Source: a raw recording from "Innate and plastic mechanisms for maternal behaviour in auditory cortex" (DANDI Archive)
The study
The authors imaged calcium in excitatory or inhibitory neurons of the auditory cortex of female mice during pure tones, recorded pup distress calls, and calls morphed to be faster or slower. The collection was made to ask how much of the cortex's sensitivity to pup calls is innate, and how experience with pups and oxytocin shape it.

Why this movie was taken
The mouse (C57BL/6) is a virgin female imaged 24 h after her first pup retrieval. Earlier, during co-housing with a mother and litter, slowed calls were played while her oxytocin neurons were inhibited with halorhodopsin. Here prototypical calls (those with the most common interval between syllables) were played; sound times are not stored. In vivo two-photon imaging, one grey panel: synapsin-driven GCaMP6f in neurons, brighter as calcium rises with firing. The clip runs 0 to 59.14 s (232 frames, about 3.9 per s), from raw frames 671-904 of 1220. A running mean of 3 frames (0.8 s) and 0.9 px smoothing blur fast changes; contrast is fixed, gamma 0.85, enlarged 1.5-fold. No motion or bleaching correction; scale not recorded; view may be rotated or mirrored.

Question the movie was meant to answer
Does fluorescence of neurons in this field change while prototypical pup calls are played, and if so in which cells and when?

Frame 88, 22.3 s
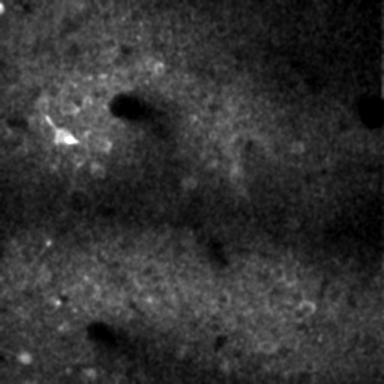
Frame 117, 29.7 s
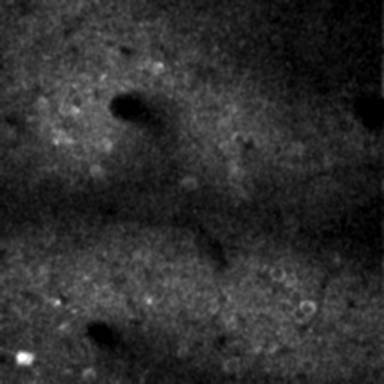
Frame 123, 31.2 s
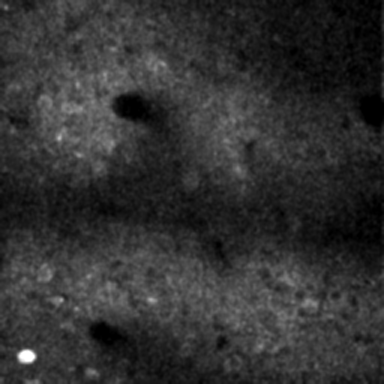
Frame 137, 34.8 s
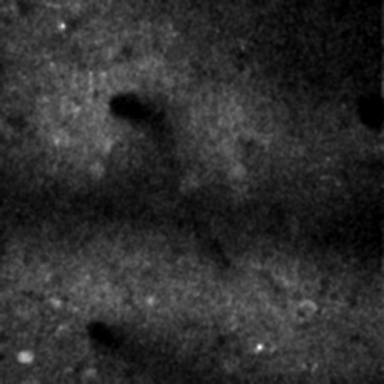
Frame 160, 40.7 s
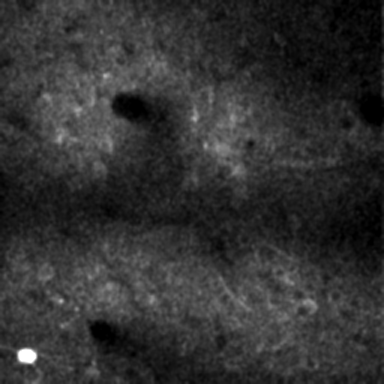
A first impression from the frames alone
The two strongest cells burst separately before the movement near 50 s, then stay bright together afterwards. Frames: the upper neuron bursts near 22 s while the filled neuron is close to its dimmest. The filled neuron surges near 9-10, 28-29 and 40.5 s without a comparable burst in the upper one. From about 52.7-53.5 s both become bright, the upper one first, and both are still very bright at 59.1 s, although the upper neuron lost most of its earlier burst within about 2 s. Established: arousal or locomotion can change cortical excitability for seconds and often comes with brain motion. Inference: the bout may mark a change of network state that lets separately driven cells fire persistently, or it may have moved the plane to better slices of both cells. The main vessels are mostly back near their earlier places late in the clip while both cells stay bright, which favours real calcium for at least part of it.

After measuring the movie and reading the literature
Two bright neurons overlap during one brain shift
In a mouse's auditory cortex, two bright neurons that had mostly lit up at different times were both bright for at least 6 seconds during one shift of the brain image, but the pairing did not clearly recur at the one other large shift seen in this mouse, and shorter overlaps happened without any large shift, so a link to movement is unproven.

What failed or could not be tested comes first. Sound times, running and pupil size are not stored, so the cause of this event is untested. Of two large movement bouts in clips showing these cells, the paired brightening occurred in one. In the other (rec_15981239) only the upper cell rose, by an amount matched at 11% of all times, and the filled cell did not follow within 9 s.

What is seen: in the first 50 s the two cells behave separately. The upper one bursts once at 21-25 s while the filled one is near its dimmest; the filled one surges near 10, 30 and 41 s without it. From about 52.6 s both are bright for 6.1 s, until the clip ends. This is during the movement, not after it: the image shifts past 3 px at 49.9 s and is still displaced and poorly matched at the end. Nor is it steady; the upper cell halves near 57 s and recovers, and the two traces are uncorrelated then (0.01).

Is it calcium? For the upper cell, yes: 24 of 24 late frames exceed both the level predicted from plane-matched quiet frames (176 against 1142 observed) and its previous non-burst maximum. The same measure recovers its known burst at 22 s, and two of two steady somata show no rise. For the filled cell the case is weaker: 24 of 24 frames exceed prediction, but only 14 exceed its usual scatter, and only 1 of 7 in well-matched frames. Its late level resembles its earlier bursts, so what is unusual is mainly the upper cell's long elevation and the overlap.

Is movement needed for overlap? No. In rec_15981235, with no shift above 2.1 px, both cells are high together 8 times, for up to 3.1 s, as often as separate activity predicts. The main clip's overlap is the longest of three, and three other cells, noticed because they were active, are also raised, while two are not clearly so. This keeps a movement contribution about even with chance or a shared call.

The running mean blurs onsets by 0.8 s and cannot create a 6 s event. Clipping understates the filled cell. The excerpt ends mid-event and covers 234 of 1220 raw frames, so recovery and other bouts are hidden.

Nearest known work, PMC10499203, already reports raised ongoing activity in auditory cortex during locomotion; PMC13326863 reports cells excited by whisking, including sound-triggered whisking. What remains is one instance in two cells of one mouse, with the source paper itself unread. It is most likely ordinary.

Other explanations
1. Ordinary overlap of two very active cells, by chance or a shared call (about 45%). For: 8 joint runs without a large shift in rec_15981235, where overlap equals the product of duty cycles (0.20 against 0.18; rec_15981239 0.13 against 0.13); failed pair repeat. Against: this joint run is the longest of three clips (6.1 s against 4.9 and 3.1), and the best 6.1 s window averages 0.73 against 0.63 and 0.56. A call driving both cells and the movement cannot be separated from this.
2. Brighter optical slice (about 5% for the upper cell, up to 20% for the filled one). For: field match stays low, lower neuropil reads about 10-15% brighter, and only 1 of 7 matched filled-cell frames is beyond normal scatter. Against: 24 of 24 upper frames, the two steady somata, and the upper cell vanishing at worst displacement (frame 199, trace 47).
3. Lasting network state AFTER the bout (about 5%). For: 12.5 s upper elevation in rec_15981239. Against: movement had not ended here, the cells fluctuate independently, and the upper cell already had a 4.4 s run in rec_15981239 before its bout.
4. Display or excerpt effects: no duplicate frames; clipping can only understate the filled cell. The 3-frame mean can blur onsets by 0.8 s but cannot make a 6 s run. The excerpt ends mid-event, so duration and recovery are unknown, and choosing 234 of 1220 frames hides other bouts.

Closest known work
Nearest: PMC10499203 (opened by passages): two-photon imaging of layer 2/3 auditory cortex in head-fixed mice; locomotion raises ongoing activity and many cells encode speed. Same: raised activity in auditory cortex cells during movement. Differs: measured running, hundreds of cells, many bouts, no pup calls. What is left as new here: only that two particular cells overlapped in one bout during pup-call playback, which is an instance and not a finding.
PMC13326863 (opened by passages): cells excited or suppressed by spontaneous and sound-triggered whisking with twitches. Same: a sound-triggered movement could link calls, shift and activity. Differs: brief, tracked events.
PMC6751373 (opened by passages): electrophysiology; heterogeneous movement effects, lower stimulus-related firing on balance.
PMC8058405 (abstract only): diverse movement effects in auditory cortex.
PMC10238096 (abstract only): cholinergic and noradrenergic axons track arousal and movement; a possible source, untested here.

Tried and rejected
First plane match: the upper cell's process drove the match to its burst frames, and the filled-cell version had no mask; redone masked, then with positive and static-cell controls. In a check only 4 (upper) and 7 (filled) of 24 late frames fall in the normal match range.
Blob counts: also peak at plane shifts in rec_15981213 and rec_15981234, so not used as evidence.
Neuropil autocorrelation for call times: weak peaks near 10 s and 20 s, not consistent between clips; rejected.
Circular-shift test on the main clip (fraction 0.0) is post hoc, on one event with autocorrelated traces, so it is not a p value. The same caution applies to the 0.6% ranks of a check, which come from overlapping windows.

